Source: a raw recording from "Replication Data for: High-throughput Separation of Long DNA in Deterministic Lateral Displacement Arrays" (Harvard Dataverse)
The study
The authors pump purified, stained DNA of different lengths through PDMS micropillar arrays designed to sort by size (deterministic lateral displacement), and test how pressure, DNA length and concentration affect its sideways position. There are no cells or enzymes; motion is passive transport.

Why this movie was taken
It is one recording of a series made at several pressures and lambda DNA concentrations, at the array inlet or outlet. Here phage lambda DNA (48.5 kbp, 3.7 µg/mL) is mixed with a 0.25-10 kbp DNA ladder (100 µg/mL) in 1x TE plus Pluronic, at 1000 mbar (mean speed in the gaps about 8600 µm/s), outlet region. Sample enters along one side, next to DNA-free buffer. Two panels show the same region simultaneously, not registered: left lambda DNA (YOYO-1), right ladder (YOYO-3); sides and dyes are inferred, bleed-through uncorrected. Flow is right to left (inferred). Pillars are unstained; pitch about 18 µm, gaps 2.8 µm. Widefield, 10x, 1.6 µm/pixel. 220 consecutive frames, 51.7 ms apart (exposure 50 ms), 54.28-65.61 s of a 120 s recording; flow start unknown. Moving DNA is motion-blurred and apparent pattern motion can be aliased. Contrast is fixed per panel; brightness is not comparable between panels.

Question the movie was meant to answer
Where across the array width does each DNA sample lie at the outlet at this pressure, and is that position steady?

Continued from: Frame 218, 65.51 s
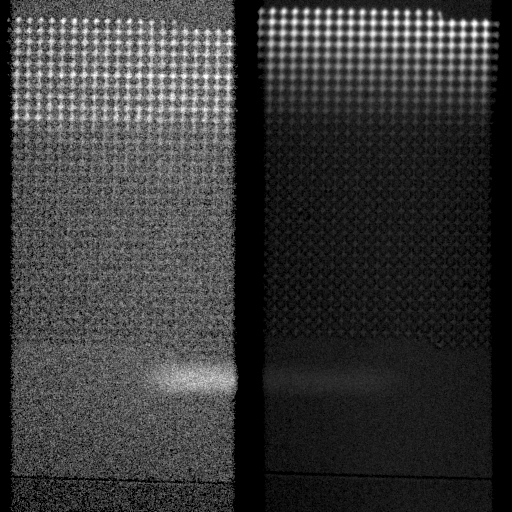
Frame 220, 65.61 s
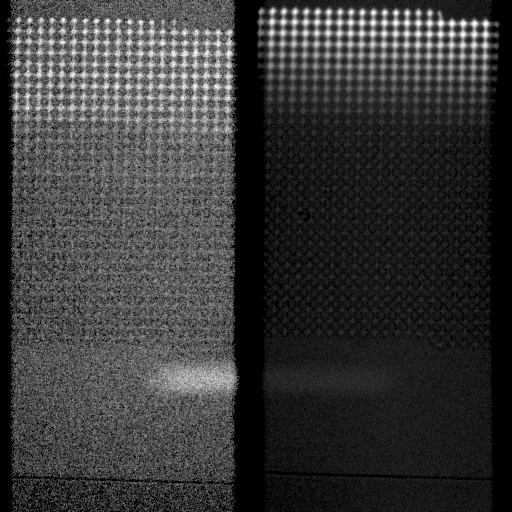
Lambda DNA ends the recording as it began, as a broad band whose inner lanes load and empty from one exposure to the next. As the tenth-lane train leaves downstream, the ninth lane leads across most of the view at 65.56 s, more strongly toward its downstream end. By 65.61 s that lane is brightest only there, while the tenth is modestly lit again and weak signal enters the upstream part of the eleventh. The ninth had received some lambda from upstream a little earlier, but its downstream excess also fits DNA slipping one lane toward the sample edge out of the tenth, the step expected of material that follows the mean flow. The new inner signal comes from upstream, so its lane was set farther up the array.

The brightness within the band evens out as the sixth lane loses its lead, so no single displaced track forms. The ladder's main rows hardly change across these exposures, so this is another redistribution of lambda within a stable stream: the lateral separation remains partial, and lambda's position is the unsteady one.

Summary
Pressure-driven flow carries purified lambda DNA and a shorter ladder past pillars that can bump effectively large objects sideways, while smaller ones follow the mean flow. Flow at this speed probably stretches lambda, making its effective size variable. Both samples lay against the same side of the array throughout. The ladder kept its position, whereas lambda's lanes repeatedly loaded and emptied.

Trains filled single lanes for roughly 50-150 ms (54.90-55.16 s) and moved at about 3 mm/s, close to the fluid's expected average. They ran deep in the band (fifth lane, 58.16 s) as well as at its edge. Lambda's band switched between an abrupt edge (57.80 s) and a soft tail (58.11 s), split into separate lanes (60.02 s), narrowed (61.32 s), and surged to the twelfth row (63.95 s) before retreating. Patterns arrived from upstream, so the supply to each lane was set farther up the array. Within the view, part of each lane's brightness (about 0.4 by regression) reappeared downstream in the next lane toward the sample edge, and none in the next lane inward. DNA following the mean flow over 16 pillars would transfer 0.32, so much of this lambda appears to follow the flow rather than being bumped. No sustained drift appeared.

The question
The movie answers this partly. Lambda fell to half height at row 10.7 ± 0.6 (range 9.4-12.4), about 165-220 µm from the sample edge, with a weaker tail beyond. The ladder fell to half height at row 6.3 ± 0.1, about 110 µm, and to a tenth near row ten. Lambda reached farther but overlapped the ladder broadly, so separation was partial. The ladder's position was steady, though its rows five to eight dimmed by 6-8% at the end; lambda's average range was stable, but its edge moved by up to three rows within 0.3 s. In the 200 mbar recording of the same sample, lambda reached farther, to half height near row 15-16, and its trains did not slip toward the sample edge, so displacement is probably weaker at 1000 mbar. Inferred dye assignment, bleed-through, the lack of an inlet view and only 11 s limit the answer.

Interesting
Lambda travelled in trains hundreds of micrometres long, far longer than one molecule (55.00-55.16 s), sometimes with dim gaps between lanes (60.02 s). The trains are clear and too strong for chance grouping; their cause is not. Elastic waves are described at about 400 µg/mL lambda, four times overlap [PMC10893274], a hundred times this sample, and trains also occur at 200 mbar, so uneven supply or clumping is at least as likely. Imaging from inlet to outlet, with and without ladder, would test it.

The slip toward the sample edge at 1000 but not 200 mbar suggests that fast flow stretches lambda until pillars no longer bump it. Confidence is moderate; following single labelled molecules over hundreds of pillars would test it.

The ladder's weak tail followed lambda's edge (61.73, 62.04 and 64.52 s). The ladder channel changed by the same fraction of lambda's change, about 0.1, in rows rich and poor in ladder, so bleed-through is likely and cotransport unlikely; single-dye controls would settle it.

A compact lambda-labelled object travelled near row nineteen at 2 mm/s with a brief kink at one pillar (57.13-57.28 s). It carried the dye of many molecules and stayed in its lane, so it may be a clump bumped farther. It is one rare event, so confidence is low. Longer, faster recordings, with lambda heated and cooled quickly to separate joined cohesive ends, would test whether aggregates cause such outliers.

